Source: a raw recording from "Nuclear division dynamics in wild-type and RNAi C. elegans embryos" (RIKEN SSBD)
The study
A collection of 3D time-lapse DIC recordings of early C. elegans embryos, either wild type or with one gene silenced by RNAi, made to measure nuclear division dynamics.

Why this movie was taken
It is one of several wild-type (N2) recordings in the collection, with no gene silenced; it was not chosen for any particular event and may be uneventful. Imaging is label-free DIC, so there is no fluorescent marker and grey levels show optical relief, not a molecule. The six panels (three across, two down) are six focal planes of the same embryo, 3.5 µm apart, in reading order; a nucleus can pass from one panel to the next, and the same nucleus may show in neighbouring panels. Which planes are upper or lower is not stated. Scale 0.158 µm per pixel. 180 frames, 40 s apart, from 0 to 119.3 min; time since fertilisation is not recorded and anterior is not marked. Each frame was shrunk and divided by its median brightness, so absolute brightness cannot be compared between frames. 26 frames are missing from this copy and are black; these are gaps, not events. No clock or scale bar is visible in the frames shown.

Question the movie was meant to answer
When and where do nuclei divide in an unperturbed early embryo, and how do their number, position and appearance change over time?

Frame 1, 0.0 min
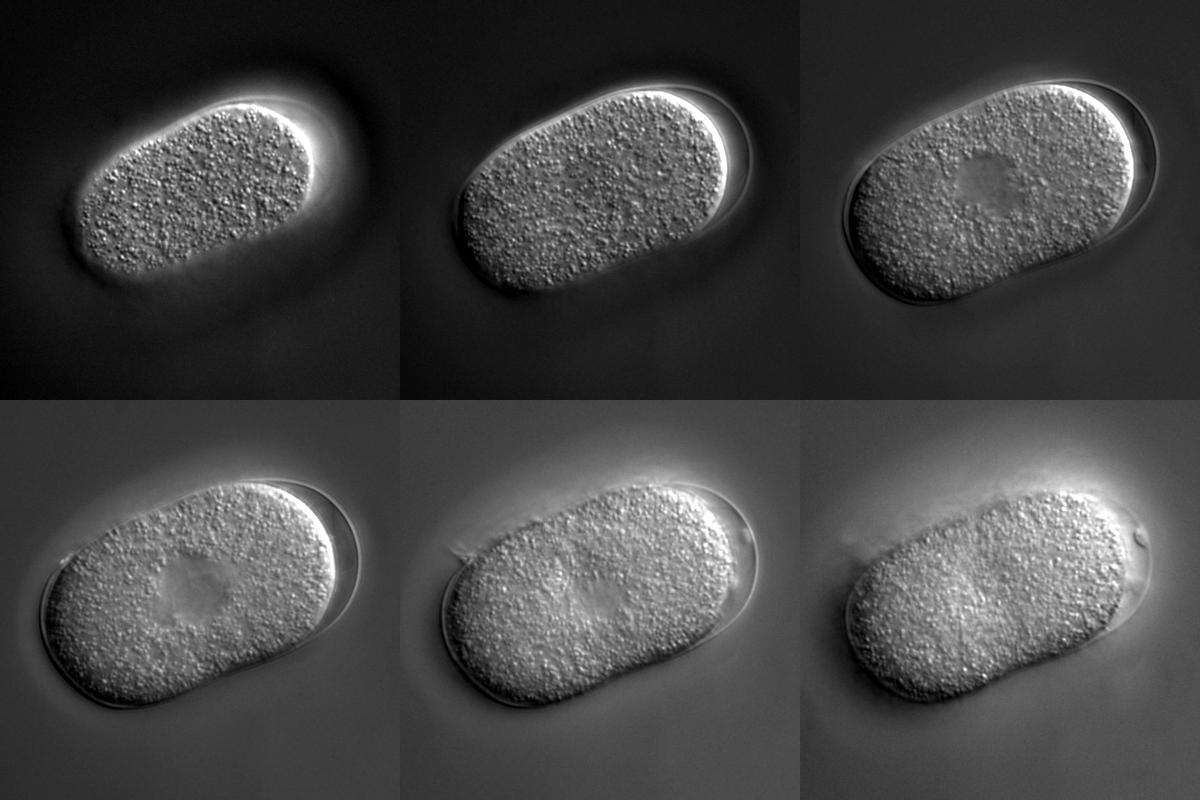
This is a *C. elegans* zygote, a single large cell inside its eggshell. Yolk granules and other organelles pack its cytoplasm and give the rough DIC relief, while nuclei and spindles exclude them and appear smooth. In wild-type embryos, the sperm-derived centrosomes help set the anterior–posterior axis and PAR proteins polarise the cortex. The maternal and paternal pronuclei meet, move with their centrosomes to the cell centre and rotate onto the long axis. Cortical dynein then pulls the spindle posteriorly, so the first division gives a larger AB and a smaller P1, whose descendants cycle at different rates. This unperturbed recording gives the baseline for the timing and position of those divisions.

The embryo is still one cell, with no furrow crossing it. A single granule-poor region lies near its centre, clearest in the third and fourth planes and fainter in the fifth, so it is several micrometres deep. With no crisp nuclear outline or second separate nucleus visible, the pronuclei have probably already met and centred, and the cell is near mitotic entry; I cannot tell joined pronuclei from an early spindle. A small body in the gap beneath the shell at one pole may be a polar body, which would tentatively make that end anterior.

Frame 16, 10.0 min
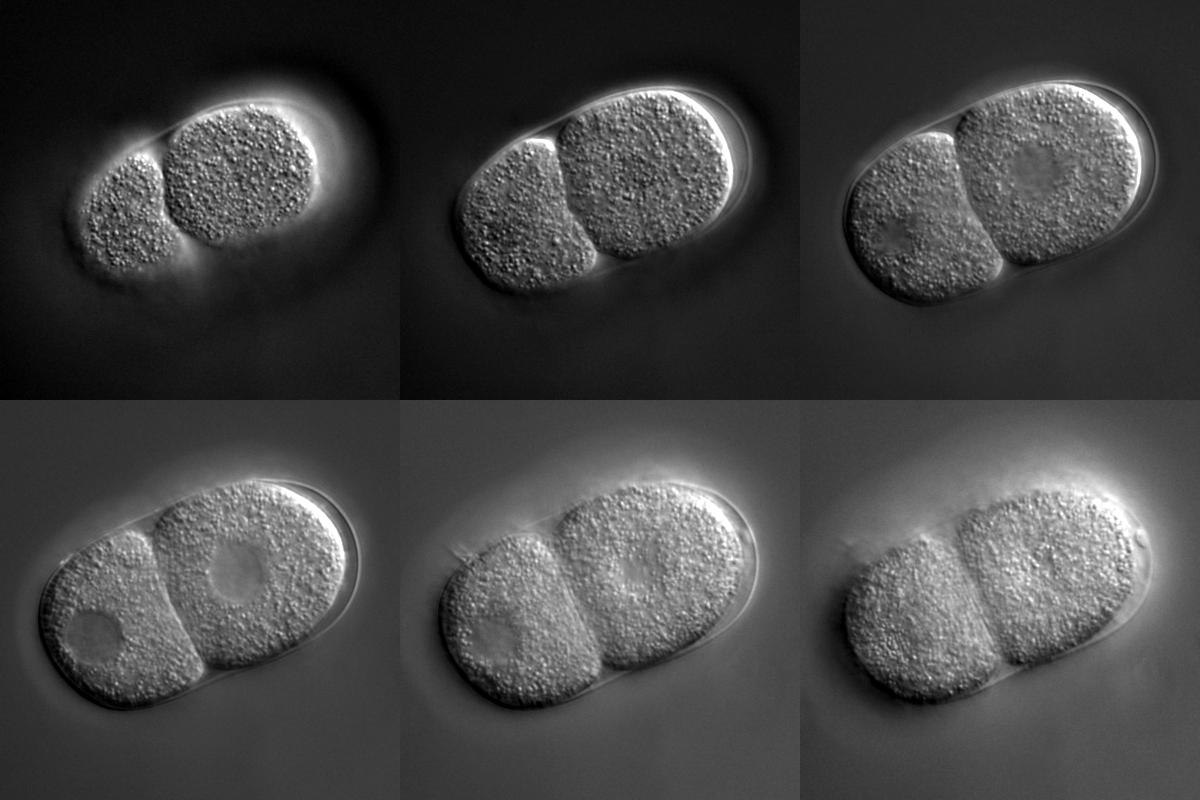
The zygote has completed its asymmetric first division, and both daughters are in interphase. The central clear region lost definition by 1.3 min, consistent with nuclear envelope breakdown and spindle assembly, which favours joined pronuclei at the start. By 3.3 min opposing furrows indented the cortex, and by 5.3 min a boundary crossed every plane. Furrowing is known to need a RhoA-driven actomyosin ring positioned by the spindle; its off-centre placement here fits a posteriorly pulled spindle.

The larger cell, at the putative polar-body end, is therefore AB, which supports calling that end anterior; the smaller is P1. Small daughter nuclei first appeared near the new boundary, then swelled and moved away from it, probably by nuclear import and envelope growth plus microtubule-based movement. AB's nucleus now sits near its cell centre, whereas P1's lies close to the posterior cortex. Neither cell shows a spindle, and P1's expected centrosome–nucleus rotation is not yet evident.

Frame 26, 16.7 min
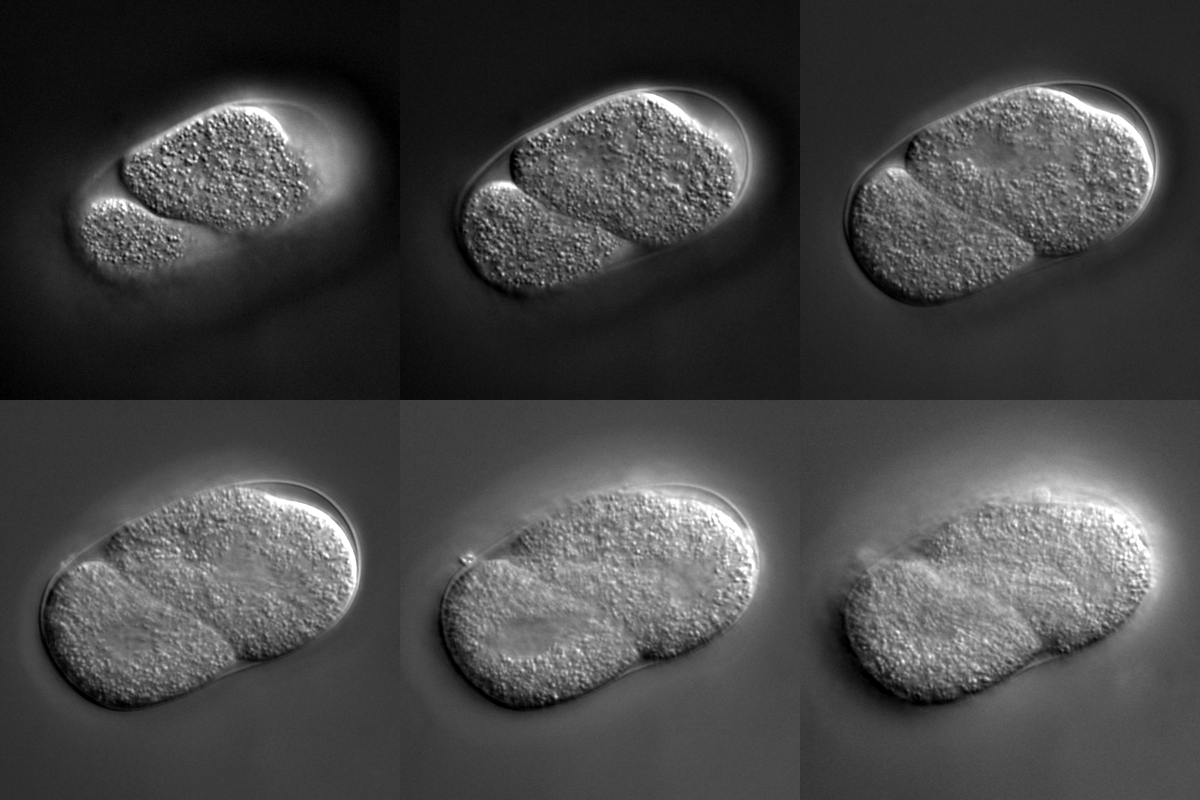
AB has entered mitosis ahead of P1, and its elongating spindle is now reshaping the embryo. AB's nuclear outline blurs by 14.7 min and is nearly gone by 15.3, consistent with envelope breakdown, while P1's nucleus stays round until 15.3. P1 lags by roughly one to two minutes; in other work this delay is attributed partly to PAR-dependent differences in mitotic activators such as PLK-1, and partly to stronger checkpoint control of replication in P1 (PMC7859328).

Between 15.3 and 16.7 min AB stretches obliquely past P1, and their boundary tilts sharply. Granule-poor patches near AB's opposite ends, in different focal planes, suggest an anaphase spindle tilted in depth. In other work AB's spindle starts transverse and then skews; confinement by the eggshell is one proposed cause, and chiral cortical actomyosin flow sets how fast the skew goes (PMC7394549). Either could turn AB here, and DIC cannot separate them. AB has no complete furrow yet.

P1's nucleus has moved from the posterior cortex toward the cell centre, as expected during centration and rotation. Its clear zone is now elongated roughly along the embryo's long axis, probably an early spindle.

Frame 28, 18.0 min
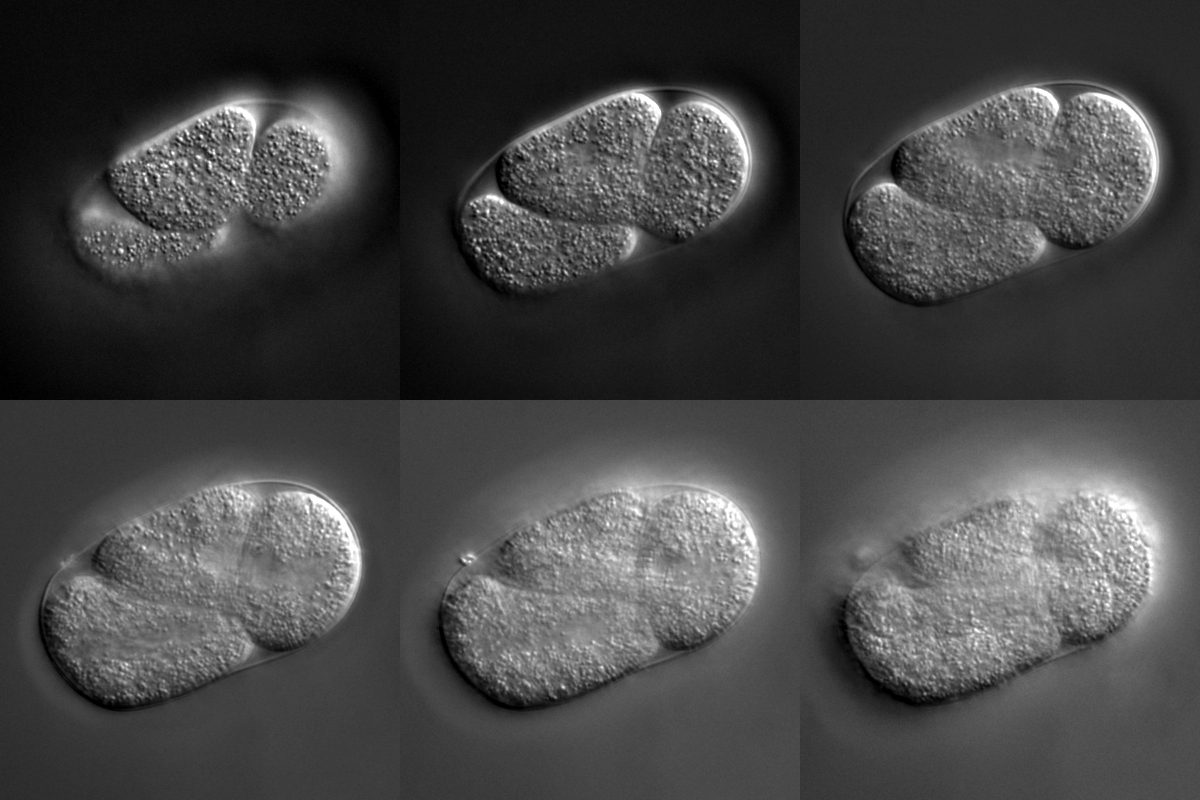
AB is now in cytokinesis, dividing into anterior ABa and ABp, which lies alongside P1. At 17.3 min AB's furrow is a notch in the surface facing away from P1; by 18.0 min a boundary crosses the first two planes, but is less distinct deeper. The furrow therefore cuts in mainly from one side in under 80 s. Actomyosin ring constriction presumably drives it, and the P1-facing cortex may be held back by adhesion.

Granule-poor zones lie in ABp in the third plane, at the new boundary in the fourth and in ABa in the fifth, supporting a spindle tilted in depth whose midzone the furrow is cutting. The daughters' unequal profiles in any one plane probably reflect that tilt.

P1 lengthens beneath ABp, while its compact clear zone gives way to a fainter lengthwise streak, probably early anaphase. P1 has no furrow, so its lag behind AB persists.

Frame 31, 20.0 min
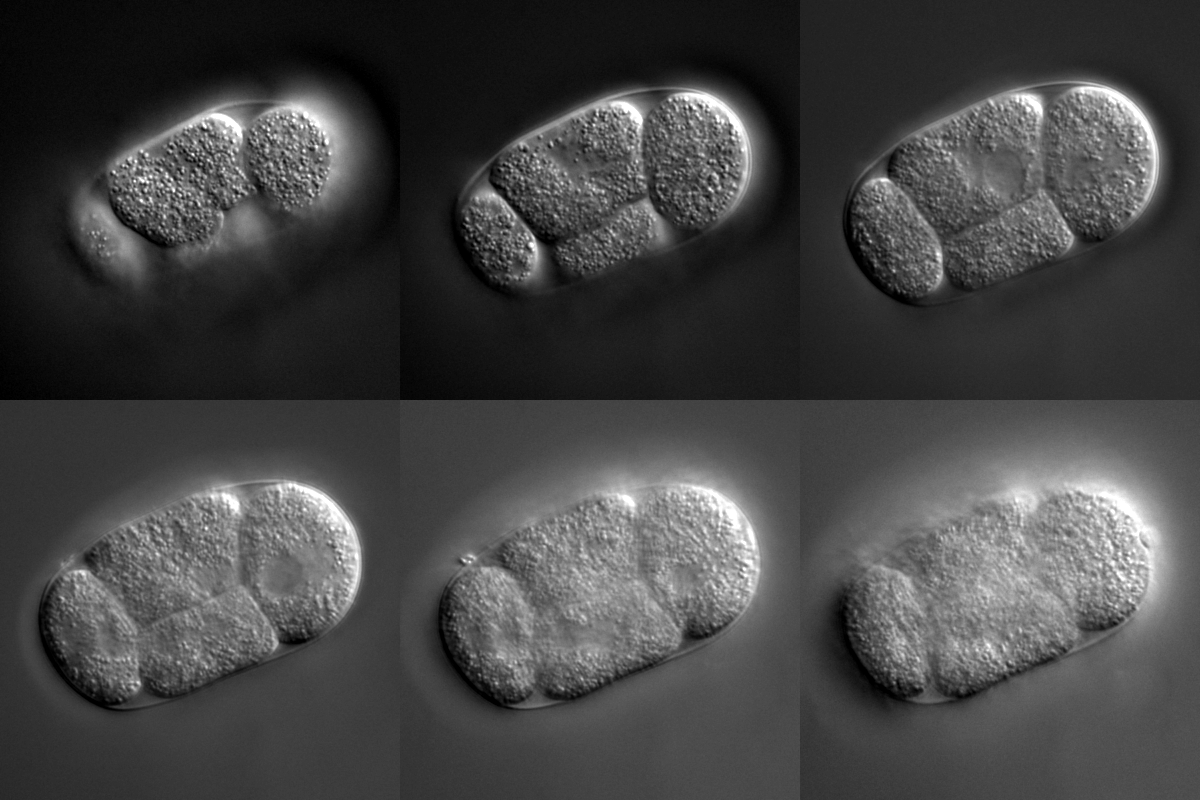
P1 has divided, giving the four-cell embryo: P2 at the posterior pole and EMS beneath ABp, between ABa and P2. P1's cortex is furrowing by 18.7 min, and a boundary separates its daughters across the planes by 19.3 min. Its furrow thus trails AB's by roughly 1.3 min, so the mitotic-entry lag has carried through to cytokinesis.

ABa and ABp are leaving mitosis: compact, round nuclei are clear by 20.0 min, in the fourth and third planes respectively, supporting a division tilted in depth. EMS and P2 show only diffuse granule-poor zones, probably nuclei still re-forming.

The cells now pack into a diamond, with ABp marking dorsal and EMS ventral. P2 abuts ABp and EMS but not ABa. In other work, P2 signals ABp through APX-1/GLP-1 Notch and polarises EMS through Wnt and Src pathways, so this arrangement would let contact distinguish ABp from ABa; DIC cannot show that signalling.

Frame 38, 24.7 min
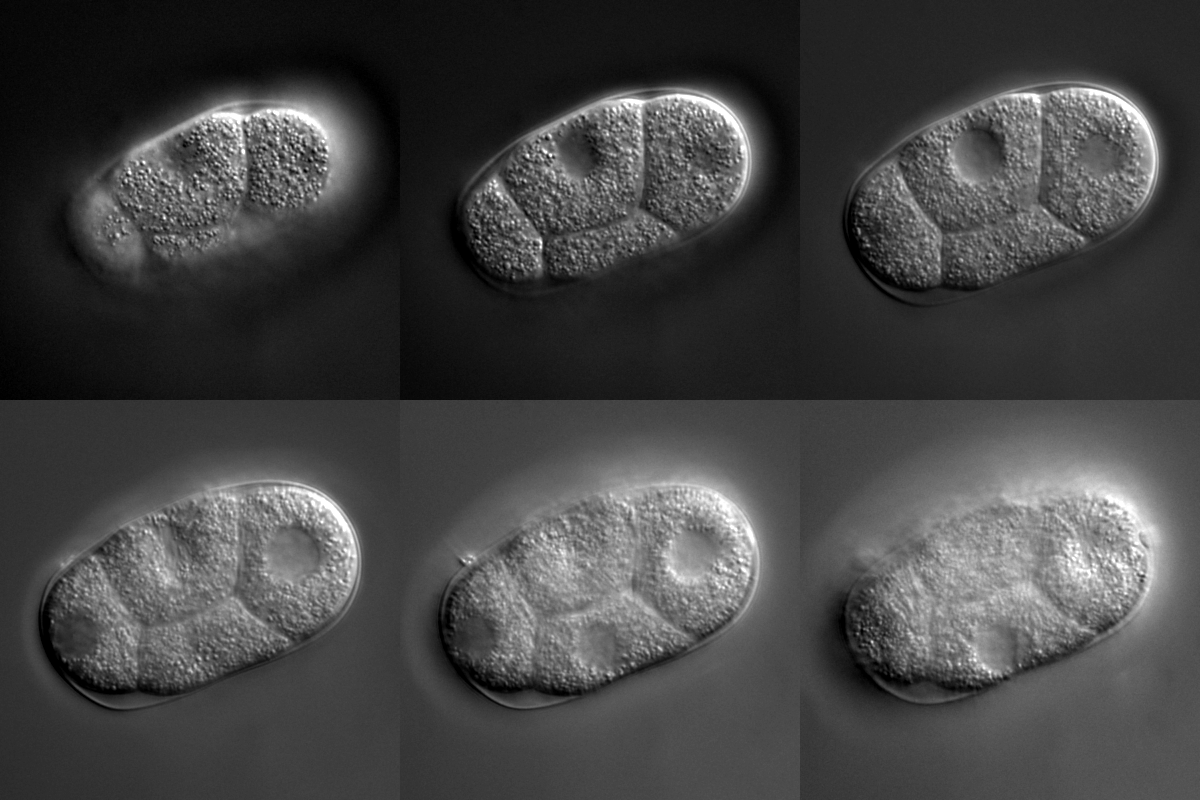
All four cells are in interphase, rebuilding and enlarging their nuclei between divisions. EMS and P2 had only diffuse clear zones at 20.0 min; by 22.7 min both contain defined nuclei in the fifth plane, which supports the earlier reading that their nuclei were re-forming. The ABa and ABp nuclei are larger and sharper by 24.7 min, fitting their head start and larger cells. Nuclear import and membrane addition probably drive this growth while DNA replicates, though DIC cannot show replication.

The nuclei also move: ABa's goes from near EMS toward its cell centre, ABp's sits closer to the dorsal cortex, and EMS's now extends into the sixth plane. Microtubule pulling on their centrosomes is a likely cause.

Meanwhile, the rounded cells flatten together, closing the clefts and broadening contacts, while fluid space opens beneath EMS and P2. Mitotic cortical tension is probably relaxing, letting cadherin-based adhesion spread the contacts. No envelope has visibly broken down yet.

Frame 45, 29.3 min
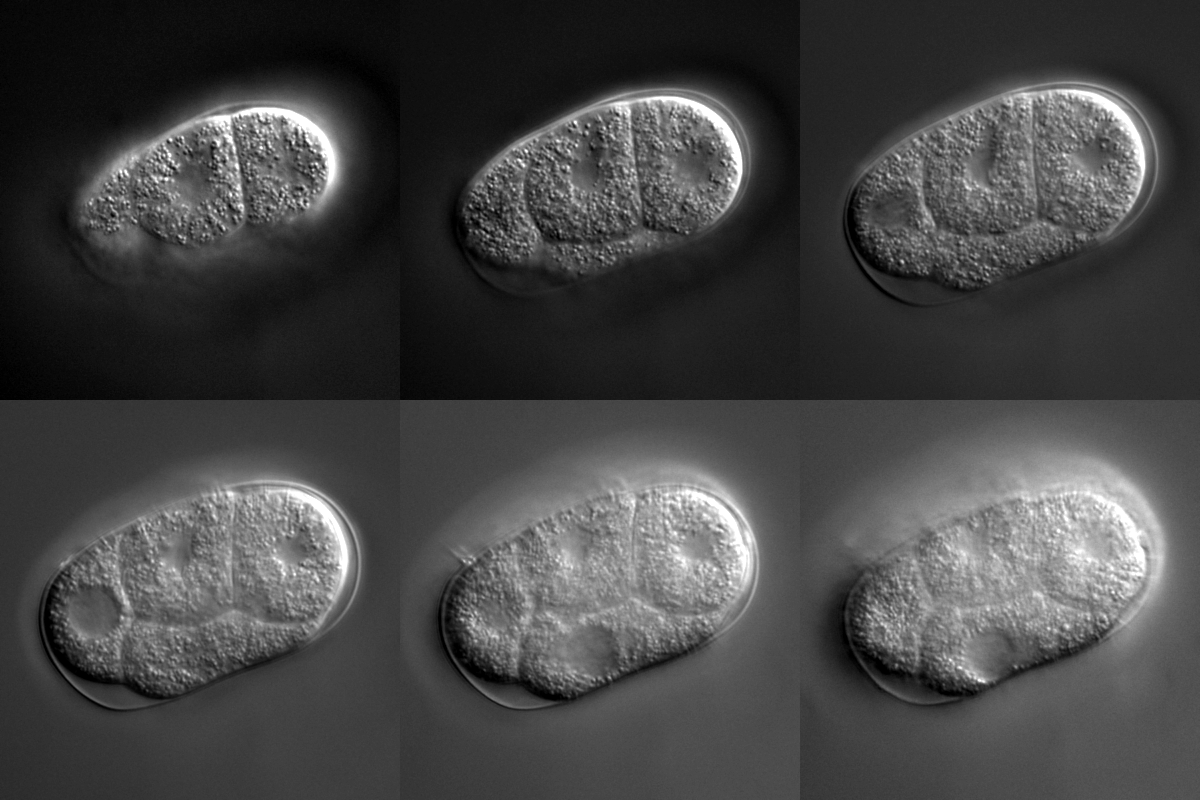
ABa and ABp have entered mitosis almost together, while EMS and P2 still hold round nuclei. The two AB nuclei have sharp outlines at 26.7 min, blur by 28.0 and are reduced to small granule-poor patches by 29.3, consistent with envelope breakdown and spindle assembly. Their near-synchrony fits sisters sharing a cell-cycle timer; the lag inherited through P1 persists in EMS and P2.

By 29.3 min, the patches recur in several planes: roughly the first to fifth in ABp and second to fifth in ABa. Both spindles therefore probably lie mostly along the viewing axis, as expected for left–right AB divisions seen from the embryo's side. Neither cell has a visible furrow.

ABp rounds against P2, probably through mitotic cortical tension, while EMS extends anteriorly beneath ABa. P2's nucleus enlarges and leaves the posterior cortex, and EMS's nucleus also grows; both cells are probably approaching mitosis, but neither shows a spindle.

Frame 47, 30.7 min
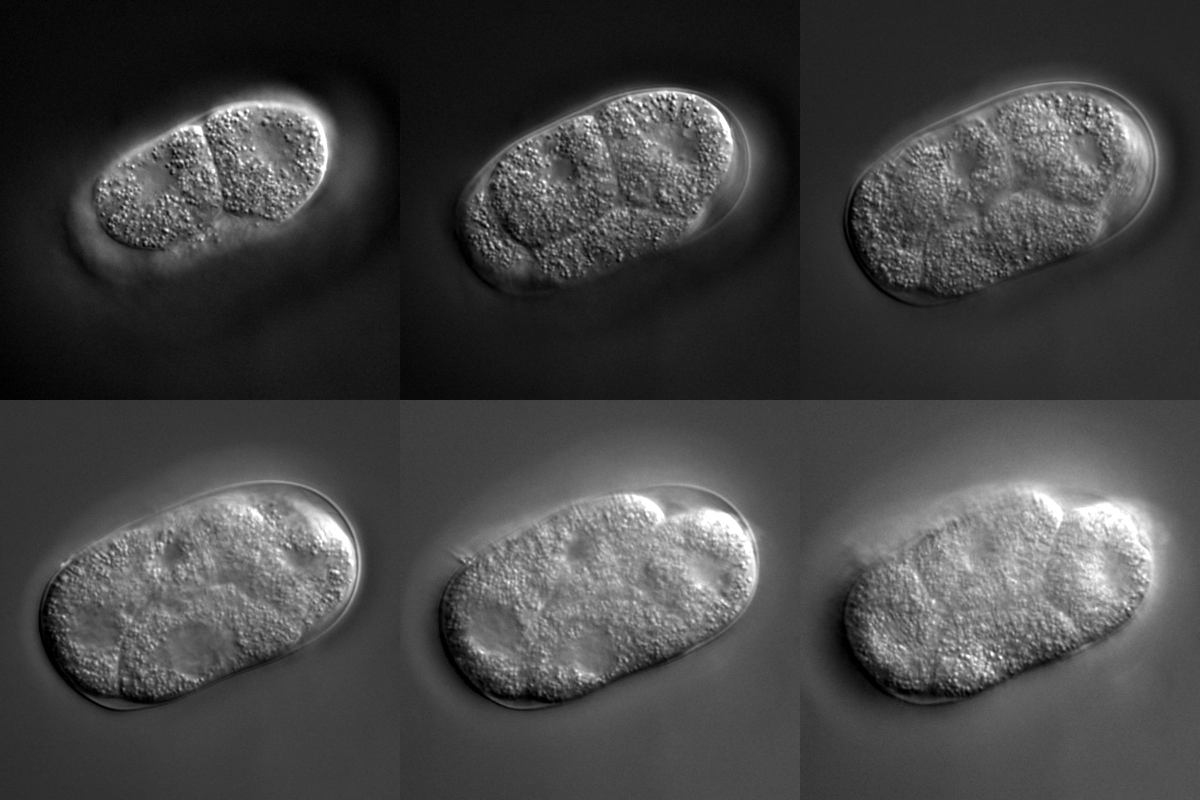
ABa and ABp are now elongating along the viewing axis and skewing, which is the embryo's first visible left–right asymmetry. Their shared boundary shifts posteriorly in the first two planes but anteriorly in the fifth and sixth by 30.7 min, so it becomes oblique and indistinct in the middle planes. ABp overrides P2 in the first plane, while ABa pulls away from the anterior shell in the second and third. This shear within 80 s fits anaphase spindles tilting together, with clear patches shifting the same way across depth. In other work, chiral actomyosin flows drive the skew and left daughters end up anterior; normal handedness would make the sixth-plane side left. I cannot yet resolve a completed furrow.

The lagging cells are displaced: P2's nucleus now shows best in the fifth plane, EMS's in the fourth, and both cells fill much of the ventral–posterior space. EMS's nucleus remains outlined; P2's is fainter, but this may be focus rather than envelope breakdown.

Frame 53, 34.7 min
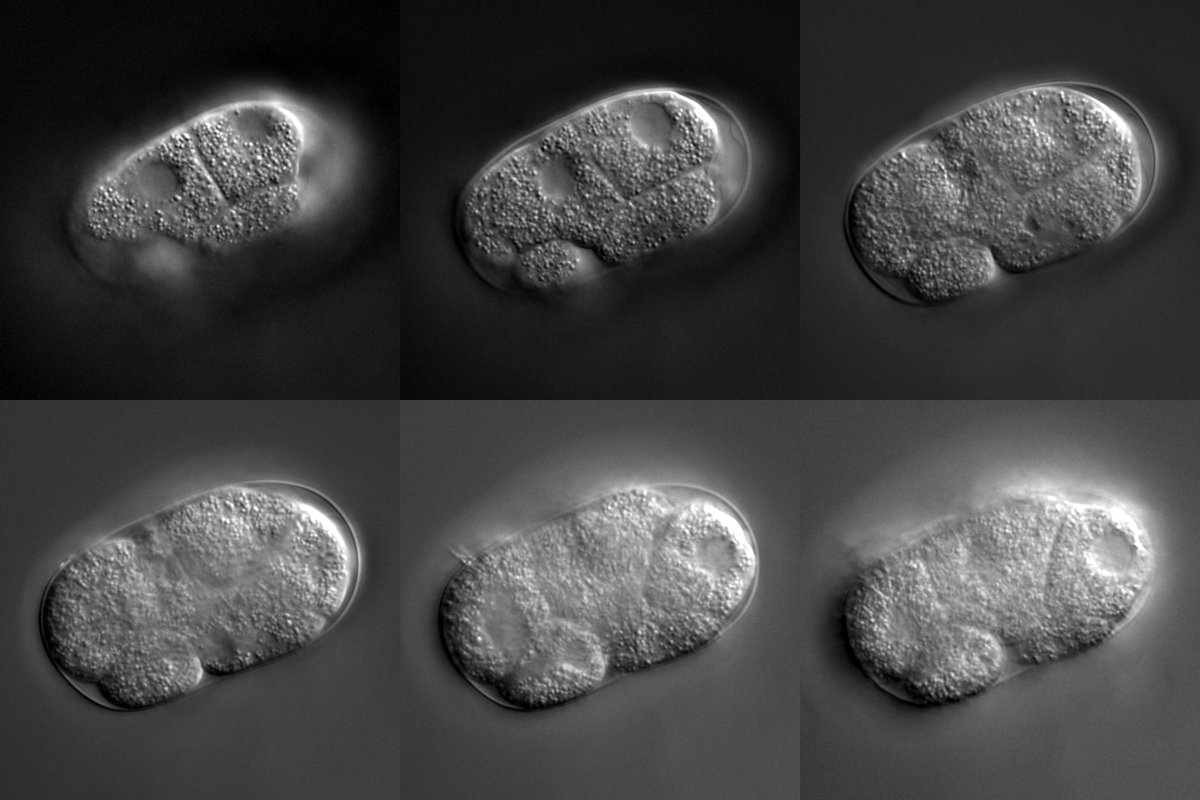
EMS has divided along the anterior–posterior axis while P2 lags, so the embryo probably now has seven cells: four AB granddaughters, MS, E and P2. EMS's nuclear outline fades by 31.3–32.0 min, its ventral surface is notched by 33.3, and a deep cleft isolates rounded E beside P2 by 34.0. MS lies anterior, beneath the AB cells. In other work, Wnt and Src signals from P2 orient this spindle and make E an endoderm founder; the division axis and P2–E contact fit that, though fate is not visible.

The AB daughters are leaving mitosis. Crisp nuclei re-form in probable ABar and ABpr in the first two planes and ABal in the fifth and sixth; ABpl's is less distinct. ABal lies anterior to ABar, so the skew has persisted as a left–right offset. Sister boundaries lie nearly face-on, so I infer completed cytokinesis mainly from these nuclei.

P2 shows a broad clear zone but no furrow, probably at or near mitosis.

